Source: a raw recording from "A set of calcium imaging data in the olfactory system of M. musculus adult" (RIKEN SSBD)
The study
The authors use in vivo two-photon GCaMP imaging in adult mice to record sensory neurons, their axon terminals in glomeruli, and mitral/tufted cells, comparing activity during nasal airflow (natural breathing, artificial sniffing or continuous flow) and during odors.

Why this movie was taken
It is one of a series of short scans of the dorsal olfactory bulb in an anesthetized mouse, recording ongoing activity of mitral/tufted cell dendrites in glomeruli with GCaMP3 (brighter when calcium rises). No odor is listed; the airflow condition and sniff times are unknown. Both panels show the same 509 x 64 µm strip, 0.66 µm per pixel (enlarged 3x). Top (gray): fluorescence, fixed contrast, gamma 0.8, lightly smoothed. Bottom: dF/F after 5 µm blur; black no change, red +12%, yellow +32%, white +60% or more, blue -10%, cyan -20%. 120 frames, 0.069 s apart, 0.0 to 8.2 s. The reference is the mean of the whole movie, not a resting baseline, so colors mean above or below average. Detector offset was not subtracted; motion and bleaching were not corrected, so movement or slow drift can also produce color. No individual structures are labelled.

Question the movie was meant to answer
Without a listed odor, does fluorescence in the mitral/tufted dendrites change over time, and if so, where and with what timing?

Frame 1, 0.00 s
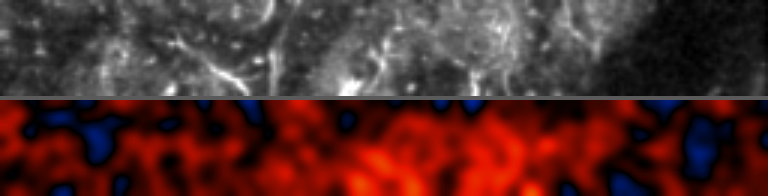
Mitral and tufted cells, the output neurons of the olfactory bulb, send apical dendrites into glomeruli, where the tufts receive glutamate from sensory axons that share one odorant receptor. Spikes and synaptic input let calcium into the tufts, and GCaMP3 reports it with a half-decay near 0.2 s after short spike trains in slices (PMC3465963), so the signal smooths and outlasts the firing. Local periglomerular and short-axon cells shape that drive by inhibition. In other work, nasal airflow without odor locks sensory neurons and tufted cells to breathing, partly because sensory neurons respond to mechanical stimulation (PMC7378796). This recording asks whether such activity appears without a listed odor.

Here the labelled processes form hazy, roundish patches of neuropil, probably glomerular tufts, crossed by bright straight segments that are probably dendritic trunks. The nearly unlabelled end may be a vessel or tissue outside the labelled layer; its dF/F is unreliable because baseline signal is so low. The scan opens with much of the strip above its movie-long average, most strongly, roughly 8 to 15%, across the central neuropil. These tufts may be caught during or just after a calcium rise. However, two other scans of this series also begin about 5 to 9% above their own means, so much of the high start probably belongs to the onset of scanning. Only a fall and recurrence would show activity.

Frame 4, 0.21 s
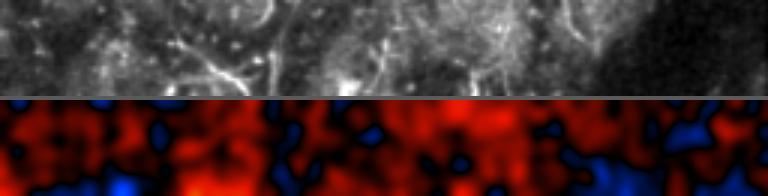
The central tufts are losing signal. Their dF/F peaks at about 8 to 17% one scan after the start, then falls to roughly 2 to 10% by 0.21 s, while the dendritic trunks keep nearly the same positions. This fits the tail of a calcium rise that began before the recording: glutamate drive or spiking wanes, and pumps and buffers clear calcium from the tufts. The speed does not rule this out, because GCaMP3 signal in other neurons halves in about 0.19 s (PMC3465963) and the movie mean used as zero is probably not these tufts' resting level. Other scans of this series also fall from a high start, so loss of signal at scan onset is an equally good explanation for part of it.

The drop is not uniform. Around the oblique, branching dendrite in the neighbouring territory, signal remains about 6 to 11% above average, and a thin side process beside it, barely visible at the start, has become distinct. That process may have filled with calcium, but a slight axial movement bringing it into focus is at least as likely. The uneven change argues against bleaching alone; further rises in the central tufts would strengthen the case for activity.

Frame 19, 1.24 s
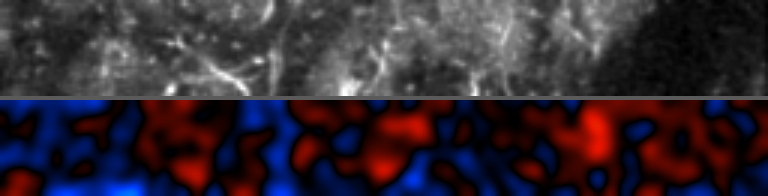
The central tufts rise and fall three times in this second, as tufts receiving repeated pulses of glutamate would. Their signal sinks to about average by 0.34 s, recovers to about 4% near 0.48 s, reaches 6 to 8% at 0.76 to 0.83 s, dips again at 1.03 s and regains about 4% at 1.17 s before fading at 1.24 s. The rises stand 0.28 to 0.41 s apart. Anesthetized mice breathe about every 0.41 s, and airflow without odor can lock sensory neurons and tufted cells to each breath (PMC7378796). Breathing is therefore a good candidate pacemaker, but it also moves the brain, and three rises are few.

The tufts do not all follow. Beside the unlabelled region, signal gains later and stays about 6 to 11% above average from 1.10 to 1.24 s, while the rounded tuft beyond the oblique dendrite drops below average. Differing input or inhibition could separate them, but tissue movement at that sharp border could too. The side process by the oblique dendrite is clearer again without a matching strong local rise, favouring a focus change over calcium filling.

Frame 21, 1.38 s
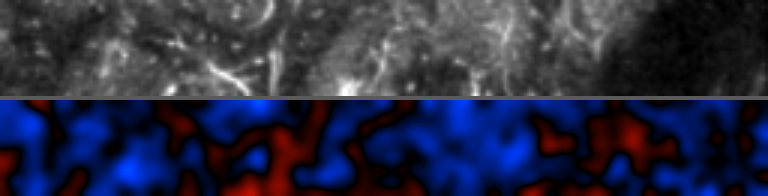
The central tufts finish losing the signal from their rise at 1.17 s: a patchy mix around the average at 1.24 s becomes mostly 2 to 9% below it by 1.38 s. This is consistent with calcium being cleared between bouts of glutamate drive. It is the fourth dip, after those at 0.34, 0.62 and 1.03 s, and the deepest, so the spacing of roughly 0.35 s is holding and fits a breath-paced input. The tufts beside the unlabelled region lag, fading from about 5% to average, so their separate timing remains possible.

Part of this decline is probably not calcium. The almost unlabelled end also slips from mostly above to mostly below average, though its dF/F is unreliable. Beside the oblique dendrite, one thin side process fades while the neighbouring upright trunk strengthens, opposite changes within 0.14 s that suggest the tissue shifted through the focal plane. Breathing could cause both movement and sensory drive, so a rhythm alone would not separate them.

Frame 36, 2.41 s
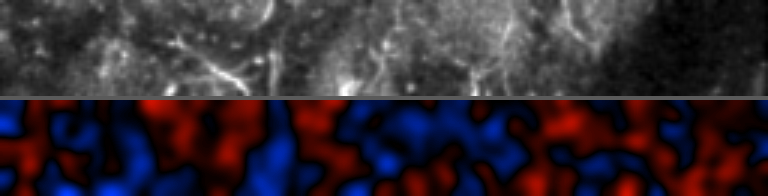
The central tufts repeat a short cycle, as mitral/tufted dendrites driven at each breath would. From the dip at 1.38 s they rise to about 4 to 8% above average at 1.52 s, fall below at 1.72 s, rise weakly at 1.86 s, dip at 2.07 s, reach about 3 to 8% at 2.21 s and are sinking again by 2.41 s. Peaks now stand 0.34 to 0.41 s apart, within the 2 to 4 Hz of breathing in anesthetized rodents (PMC7378796). GCaMP3 would blunt calcium swings this brief but not erase them, given its half-decay near 0.2 s (PMC3465963), so small swings on a higher level are what airflow-driven input could leave. No slower, sustained response is added.

Tissue pulsation at the breathing rate remains an alternative, because it would share the timing. The upright trunk brightens at 1.45 s, one scan before the centre, rather than with it. By 2.41 s a side process beside the oblique dendrite is clear again while the trunk has weakened, reversing their earlier exchange, as a returning focal plane could. The rounded tuft and the tufts beyond it do not follow the 1.52 s rise, so the cycle is not a uniform change of brightness.

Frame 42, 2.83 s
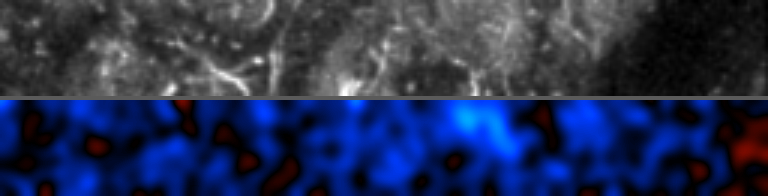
The mitral/tufted tufts fall to their lowest shared level so far, on the beat of the earlier cycle. The central neuropil dips at 2.48 s, gains only about 1% at 2.62 s, and by 2.83 s lies mostly 3 to 14% below average, with the tufts beside the unlabelled region about 7% below and other territories about 3 to 4% below. The dips at 2.07, 2.48 and 2.83 s keep the spacing of 0.34 to 0.41 s, so this looks like a deeper trough between breaths rather than a separate event.

Separate glomeruli usually receive different receptor inputs, so a shared drop suggests a common cause: a lull in airflow-driven glutamate release, broad inhibition, or tissue movement with breathing. The side processes beside the oblique dendrite stay clear here, whereas one faded in the 1.38 s dip, so this is not simply the same focus shift repeated. The preceding rise was weak, so a weaker breath-driven input may have let the tufts sink further. Whether they rebound on schedule will show if the cycle continues.

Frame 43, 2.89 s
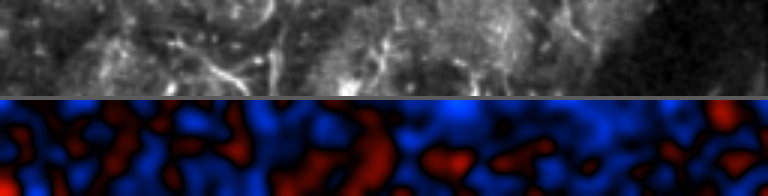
The mitral/tufted tufts start to recover within one scan of the low at 2.83 s, as expected if another breath-paced input is arriving. The central neuropil bordering the trunk bases returns to average or slightly above, while the tufts beside the unlabelled region remain about 4 to 8% below. The earlier cycle peaked about 0.14 s after each trough, so a recovery beginning now is on time.

Calcium entry could lift GCaMP3 this fast, though no territory rises clearly above its earlier level. Because the low falls where the cycle predicts, a momentary loss of excitation or collection is a poor explanation. The trunks and oblique dendrite keep their positions to a small fraction of a micrometre, so sideways movement is small, but axial movement with each breath would follow the same timing and is not excluded. The deficit left beside the unlabelled region could be lower local activity, or simply a later recovery.

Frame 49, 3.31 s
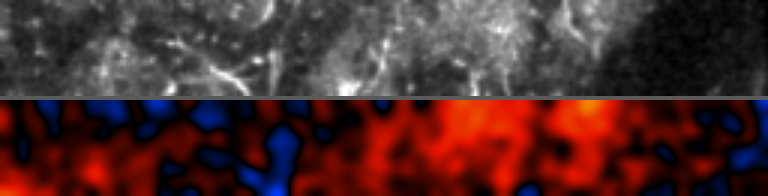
The central tufts and their neighbours beside the unlabelled region probably take in calcium together, in the strongest rise since the opening scans. After the weak peak at 2.96 s they sit mostly below average through 3.17 s, then climb at 3.24 s and reach about 6 to 14% in the upper central neuropil and 3 to 15% beside the unlabelled region at 3.31 s. The rise comes one cycle, 0.34 s, after the last peak, so it looks like an unusually strong beat: more glutamate from sensory axons on one breath, or stronger firing to the same input.

The rise is selective: the tufts beyond the rounded tuft gain only a few percent, the oblique dendrite's territory stays near average, and the upright trunk lies about 5% below. Uneven receptor input could explain this, and bleaching or a uniform brightness change could not. The trunk's low value need not mean an exchange of focus, since it brightened a scan ahead of the centre at 1.45 s too. The tufts beside the unlabelled region, which follow the cycle poorly, join this beat strongly. A decay near GCaMP3's half-time of 0.2 s would be the key support.

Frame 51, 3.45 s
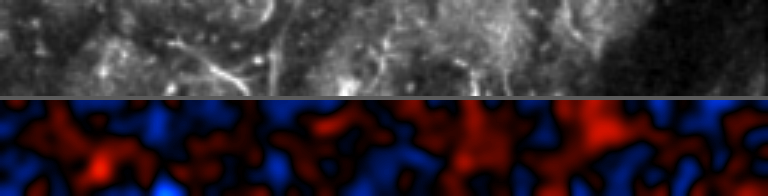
The central tufts lose most of their rise within two scans, while their neighbours fade more as calcium-loaded GCaMP3 should. The upper central neuropil goes from about 12% on average at 3.31 s to 7% at 3.38 s and 3% at 3.45 s. The tufts beside the unlabelled region go from 10% to 7% and 5% without a break, roughly halving in 0.14 s. That is close to the half-decay of 0.19 s measured for GCaMP3 in slices (PMC3465963), and both figures are set against the movie mean, which may lie above the resting level, so neither fall is too fast for clearance. A calcium burst at 3.31 s remains the better reading, with the centre's faster fall helped by the downswing of its cycle.

Movement is not excluded. The bent dendrite beside the unlabelled region changes sharpness slightly between 3.38 and 3.45 s. A small patch in the rounded tuft also stays raised, too local to suggest a shared airflow response.

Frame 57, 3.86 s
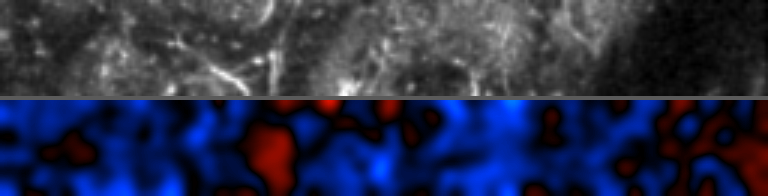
The mitral/tufted tufts complete another cycle, a modest rise followed by a shared drop. The central tufts dip to about average at 3.51 s, gain about 3 to 7% at 3.65 s and by 3.86 s lie mostly 2 to 9% below, along with the tufts beside the unlabelled region and the oblique dendrite's territory. Dips at 3.17, 3.51 and 3.86 s and peaks at 3.31 and 3.65 s keep one steady spacing near 0.34 s, as breath-by-breath airflow would impose. The rounded tuft rises slightly earlier, to about 6% at 3.58 s.

The upright trunk is about 6% above average at 3.86 s while its neighbours sink. This is less an opposition than a lead: it turned up at 3.51 s, ahead of the centre's peak at 3.65 s, and has turned up again before the centre. Such a phase difference could reflect earlier input to that cell, since mitral and tufted cells lock to the breath at different times (PMC7378796), or tissue moving through focus in step with breathing. The spread of phases argues against a uniform loss of excitation or collection.

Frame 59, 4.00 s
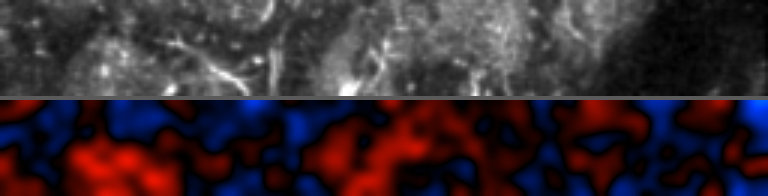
The mitral/tufted tufts rise again on schedule, two scans after the shared dip, and two territories overshoot. Most neuropil is a patchwork near average at 3.93 s. By 4.00 s the rounded tuft beyond the oblique dendrite reaches about 7 to 10% above average, and the part of the central neuropil around the bright branching process about 4 to 8%. The first rise roughly follows that tuft's outline and is its highest level so far, slightly above its gains at 3.31 and 3.58 s, as expected if one glomerulus's sensory axons released more glutamate on this beat. Calcium entry could lift GCaMP3 this fast.

Movement remains an alternative. Bright spots within the rounded tuft change in sharpness, and the upright trunk, again ahead of the others, is already back to about average. The rest of the centre and the tufts beside the unlabelled region gain only weakly, so a uniform brightness change cannot explain the pattern. Signal lasting several more scans within the tuft's borders would favour calcium.

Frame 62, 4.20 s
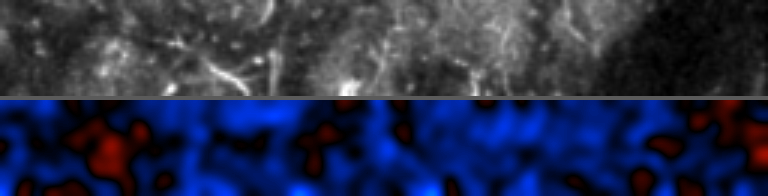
The rounded tuft beyond the oblique dendrite keeps its raised signal longer than its neighbours, as a separately driven glomerulus might. Its excess shrinks from about 7 to 10% at 4.00 s through about 3% on average at 4.13 s to a core of roughly 4% at 4.20 s, while the central neuropil loses its gain after 4.07 s and ends mostly 3 to 8% below average. This partly meets the persistence test: a burst of glutamate followed by calcium clearance could leave such a fading, tuft-centred signal, and halving in about 0.13 s is only slightly faster than GCaMP3 allows.

The surviving core, however, overlies bright spots whose sharpness changes, so dendrites moving through focus could also contribute. The centre's dip comes 0.34 s after the last one, as did the dip at 3.86 s after 3.51 s, so it belongs to the steady cycle. The upright trunk is low too at 4.20 s, but it sank first, at 4.13 s, keeping its lead over the centre and arguing against a shared loss of excitation.

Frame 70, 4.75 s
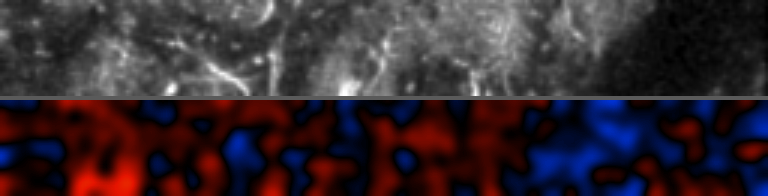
The rounded tuft beyond the oblique dendrite stays the most active-looking territory, and it pulses with the shared cycle. It reaches about 5% on average at 4.34 s, loses this by 4.55 to 4.62 s, then regains about 6% overall and 8 to 13% at its base by 4.75 s. The central tufts peak at the same times, only about 1% above average at 4.34 and 4.75 s, and fall to about 7% below at 4.62 s. A breath-paced input that is stronger in one glomerulus would give this shared timing with unequal level.

The tufts beside the unlabelled region instead stay about 3 to 8% below average from 4.27 s onward. Lower sensory drive or stronger inhibition could hold them down, but so could a slow tilt or axial drift. The rounded tuft's bright spots blur into haze as its signal rises at 4.75 s, and at 4.69 s the upright trunk gains a scan before the centre while tissue beside it loses, so movement may still contribute.

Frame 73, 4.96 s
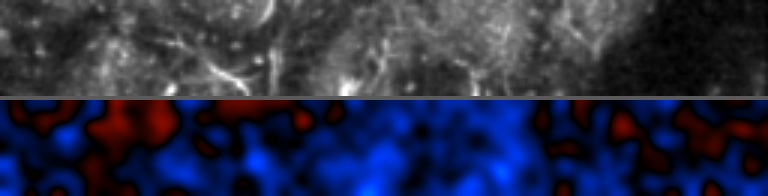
The central tufts lose signal in steps over three scans, the downstroke of another cycle and a time course that suits calcium leaving after glutamate drive wanes. They go from about 2% above average at 4.75 s through a patchwork to mostly 3 to 9% below by 4.96 s, 0.34 s after the previous trough at 4.62 s. The deficit ends near the central tuft's border with the tufts beside the unlabelled region, while the trunks stay sharp, so the cycle is stronger in some glomeruli than in their neighbours. The deficit also spreads past the tuft toward the oblique dendrite.

The tufts beside the unlabelled region return to around average by 4.82 s, which makes the slow drift I suggested for them less likely, and they barely take part in this fall. In the rounded tuft, the excess moves from the base to the opposite edge as it shrinks. That shift within one tuft is not what a uniform change in its sensory input predicts and leaves room for tissue moving through focus.

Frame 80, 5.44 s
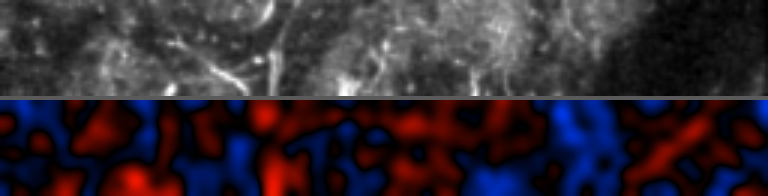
The central tufts keep cycling but about a lower level, as tufts with weaker glutamate drive or stronger inhibition might. They are mostly 5 to 7% below average at 4.96 and 5.03 s, come back to about 1% below at 5.10 s, sink again to about 6% below at 5.31 s and regain average by 5.44 s. The return at 5.10 s and the next low are one cycle, about 0.34 s, after their predecessors, so they do not interrupt the low spell; the breath-paced swing rides on top of it. The deficit at 5.24 to 5.31 s includes the tufts beside the unlabelled region.

The rounded tuft peaks on the same beat as the centre but from a higher level, reaching about 7 to 10% at 5.10 s and falling to a weak mixture by 5.24 s. By 5.44 s the centre is a patchwork with weak gains, while the upright trunk and its thin continuation are clear and the trunk is roughly 8% above average. The trunk has led the centre before, so this may be timing, a focal shift, or both.

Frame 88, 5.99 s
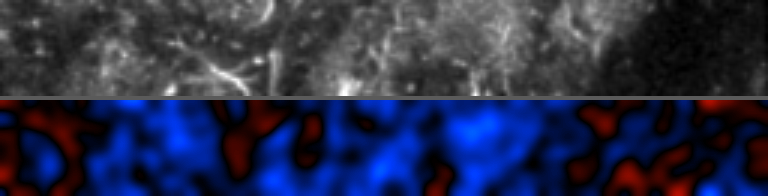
The mitral/tufted tufts cycle about their lowest shared level so far, consistent with weak glutamate drive or broad inhibition leaving dendritic calcium low. The central tufts peak about 2% above average at 5.51 s, drop to about 4% below at 5.72 s, recover only to average at 5.86 s and by 5.99 s lie mostly 5 to 12% below. The beats keep their spacing of 0.34 to 0.41 s, so the swings look breath-paced while the level beneath them sinks.

Bleaching is an unlikely cause of a low that deepens within half a second. Movement may contribute: the upright trunk goes from about average to roughly 9% below, while the tissue around the bent dendrite beside the unlabelled region returns toward average. Those neighbouring tufts lie about 6 to 7% below average at 5.72 to 5.79 s but near average from 5.86 to 5.93 s, so their level changes with different timing from the centre. Quieter central tufts are plausible, but a slower axial shift is not excluded.

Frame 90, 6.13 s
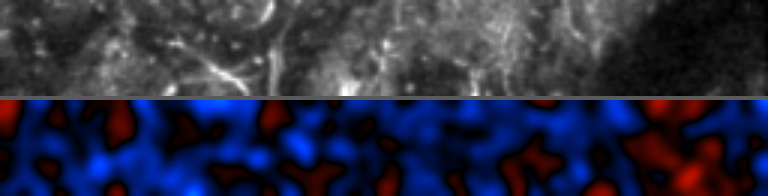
The central tufts stay low for one more scan and then partly recover, as the cycle predicts. At 6.06 s the deficit is still about 7% on average and roughly 12% at its deepest, but this core has moved toward the tuft edge away from the trunk bases. By 6.13 s most of the centre lies only about 0 to 5% below average, with small weak gains. Renewed glutamate drive or waning inhibition could lift calcium this quickly, but the tufts only approach their mean, so no response beyond the ongoing swing is visible. A deficit that moves within one tuft is not what a uniform pause in its sensory input predicts.

The upright trunk recovers from about 9% below average to about its mean by 6.06 s, again a scan before the centre. The oblique dendrite's territory, the rounded tuft and the tufts beside the unlabelled region remain about 4 to 5% below average, so the low level itself has not ended and lower activity in several glomeruli remains possible.

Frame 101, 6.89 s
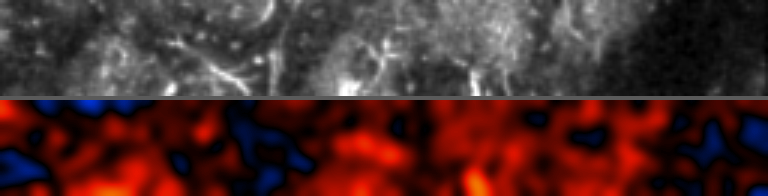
The mitral/tufted tufts leave their long low and probably take in calcium, in the broadest rise since the opening scans. Most tufts stay below average through 6.41 s, with the cycle weak in the centre. Recovery starts unevenly at 6.48 s, when one central trunk base jumps from average to about 12% and then 20% a scan later, and the rounded tuft's base gains about 9%. The tufts beside the unlabelled region remain about 7% down and catch up by 6.62 s. A signal gain this late argues against bleaching as the cause of the low.

The centre reaches roughly 5 to 11% at 6.62 s, falls near average at 6.75 s, and rises to about 5 to 10% by 6.89 s, when the rounded tuft's base reaches about 8 to 17%. These are successive beats of the ongoing cycle on a raised level. The tufts beside the unlabelled region stay raised after 6.62 s and the trunk base throughout, bridging the centre's dip as lingering calcium would. Stronger airflow-driven glutamate release or a burst of firing could do this, with different glomerular timing. The trunk base keeps its position and width, which makes sideways movement a poor explanation for its jump.

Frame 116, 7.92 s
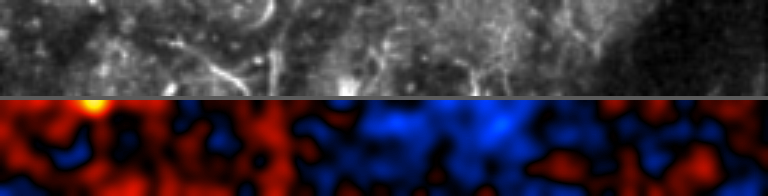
The broad tuft rise does not last, but one dendritic trunk base in the centre fades as calcium-loaded GCaMP3 should. It holds about 20% above average until 6.89 s, is down to about 10% by 7.17 to 7.24 s and reaches average by 7.44 to 7.51 s, bridging several cycles of the surrounding tuft. This halving in about 0.25 to 0.3 s fits GCaMP3, and the trunk stays in place and equally wide. Spiking or strong local input to that one mitral/tufted cell is therefore the best-supported calcium event so far, although the trunk lies at the strip edge and axial movement was not measured. The tufts beside the unlabelled region fade over the same period, reaching average by 7.10 s.

The central tufts keep swinging, with dips at 7.17, 7.51 and 7.86 s, and by 7.92 s are mostly 2 to 10% down, while the rounded tuft's base and the upright trunk are about 7% above average, ahead of the centre. A spot beside the rounded tuft begins to climb near 7.24 to 7.30 s, reaches about 20% by 7.44 s and about 40% at 7.92 s. It may be a process filling with calcium. Its neighbours hold their places, so sideways drift into the field is unlikely, but an axial shift could still bring it into view.

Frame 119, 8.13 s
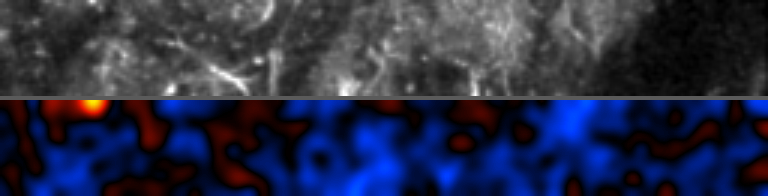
The mitral/tufted tufts pass through one more beat of their cycle and drift into another shared low near the end of the recording. The central deficit at 7.92 s largely breaks up by 7.99 s, and part of the centre is slightly positive at 8.06 s, about 0.34 s after the previous peak at 7.72 s, so the recovery is on time and no separate response is needed. The rounded tuft's base, about 7 to 12% above average at 7.99 s, loses its gain over two scans, earlier than the centre. By 8.13 s the central tufts and those beside the unlabelled region lie mostly 4 to 7% below average. Waning airflow-driven glutamate at the end of a breath could quiet them.

The spot beside the rounded tuft stands apart: it dips to roughly 22% by 8.06 s and is near 30% again at 8.13 s. Its persistence shows that it does not follow the shared fall or the cycle. A process that stays loaded with calcium is possible, but at the strip edge a process brought into focus by a lasting axial shift fits too.

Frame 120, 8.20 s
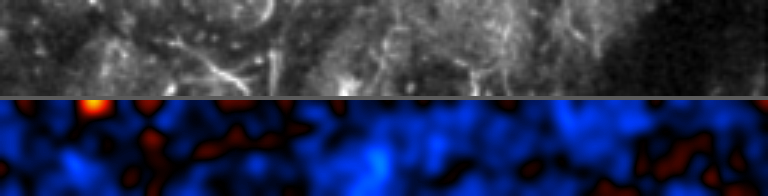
The central mitral/tufted tufts and those beside the unlabelled region sink further as the recording ends, consistent with a pause in glutamate drive between breaths. The last small gains in the central tuft disappear within this scan, leaving most of it 1 to 12% below average and about 14% below near one trunk base. The low now spans two scans, about where the cycle places its next trough, and the movie stops before the rebound can be seen. The edge spot stays near 27%, independent of the shared fall, with its origin unresolved.

Over the whole movie, fluorescence does vary, and in the central tufts it does so rhythmically: about 23 cycles at 2.8 Hz, one every 0.36 s, swinging about 6 to 7% from trough to peak on slower changes in level. The rounded tuft shares the rhythm more weakly, the upright trunk leads by about 0.08 s, and the tufts beside the unlabelled region hardly follow it. The rate is within the breathing range of anesthetized rodents, 2 to 4 Hz (PMC7378796), so sniff-driven activity is likely, but the tissue also shifts by a fraction of a micrometre at that rate. The slowly fading trunk base near 7 s is the better case for a separate calcium event. The high opening is not, since other scans in the series start high too. Without a breathing or airflow trace, the rhythm cannot be tied to sniffing with certainty.

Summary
Mitral and tufted cells receive glutamate from sensory axons in glomerular tufts, where local inhibition shapes their drive. Spikes and synaptic input raise dendritic calcium, which GCaMP3 reports with a half-decay near 0.2 s (PMC3465963). The central tufts opened about 8 to 17% above the movie mean and lost much of that by 0.21 s, but other scans of this series also start high, so this is weak evidence for activity. From then on the central tufts rose and fell about every 0.36 s, roughly 23 cycles at 2.8 Hz, by about 6 to 7% from trough to peak. One beat, at 3.31 s, was stronger (6 to 14%) and spread to the tufts beside the unlabelled region, which faded over about 0.2 s. The rounded tuft beyond the oblique dendrite stood above its neighbours on several beats from 4.00 to 5.10 s. The level beneath the rhythm was low for most of 4.62 to 5.37 s and 5.65 to 6.41 s, then rose across most tufts by 6.62 to 6.89 s. One trunk base jumped at 6.48 s, stayed near 20% until 6.89 s and faded to average by about 7.5 s. The tufts ended low at 8.20 s.

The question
Yes, fluorescence changes without a listed odor, and the main change is rhythmic. The 2.8 Hz cycle accounts for nearly half of the variance in the central tufts and keeps its phase throughout the movie. It is weaker in the rounded tuft, appears in the upright trunk about 0.08 s earlier, is not distinguishable from noise beside the unlabelled region, and is only about 0.4% in the unlabelled end. Two other scans of the series show similar rhythms, at 2.7 and 2.9 Hz, also limited to parts of the strip. Anesthetized rodents breathe at 2 to 4 Hz, and odor-free airflow locks tufted cells and sensory axons to the breath (PMC7378796), so breath-driven glutamate release is the likely cause. The movie does not establish that it is calcium: the tissue also moves at 2.8 Hz, by less than 0.1 µm in the plane, and removing that movement statistically about halves the rhythm without abolishing it. Axial movement was not measured. Bleaching is small after the first second. Slower changes in level, the strong beat at 3.31 s and the trunk event from 6.48 s add to the rhythm. Without airflow or breathing records, no cycle can be assigned to inhalation.

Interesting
The rhythm differs between neighbouring territories: strong in the central tufts, weaker in the rounded tuft, and nearly absent beside the unlabelled region. Glomeruli whose receptors differ in airflow sensitivity, or mitral and tufted cells locking to different phases, could cause this. Confidence is high that the rhythm is real and moderate that part of it is calcium. A simultaneous airflow record, imposed sniff rates, nostril occlusion and a calcium-insensitive red marker would separate activity from breathing movement.

The central trunk base jumped within two scans at 6.48 s and took about half a second after 6.89 s to return to average, outlasting several beats of the surrounding tuft. One mitral/tufted cell may have fired a burst or received strong local input. Confidence is moderate: its position and width did not change, but it lies at the strip edge. A wider field, fast imaging of the trunk and its soma, or a targeted electrical recording would help.

A spot beside the rounded tuft stayed dim until about 7.24 s, then climbed to about 40% at 7.92 s and remained near 30% to the end while its neighbours kept their places. It could be a process that filled with calcium and stayed loaded, or one brought into focus by an axial shift. Confidence is low. A taller field with volume imaging would show which cell it belongs to and whether it moved.

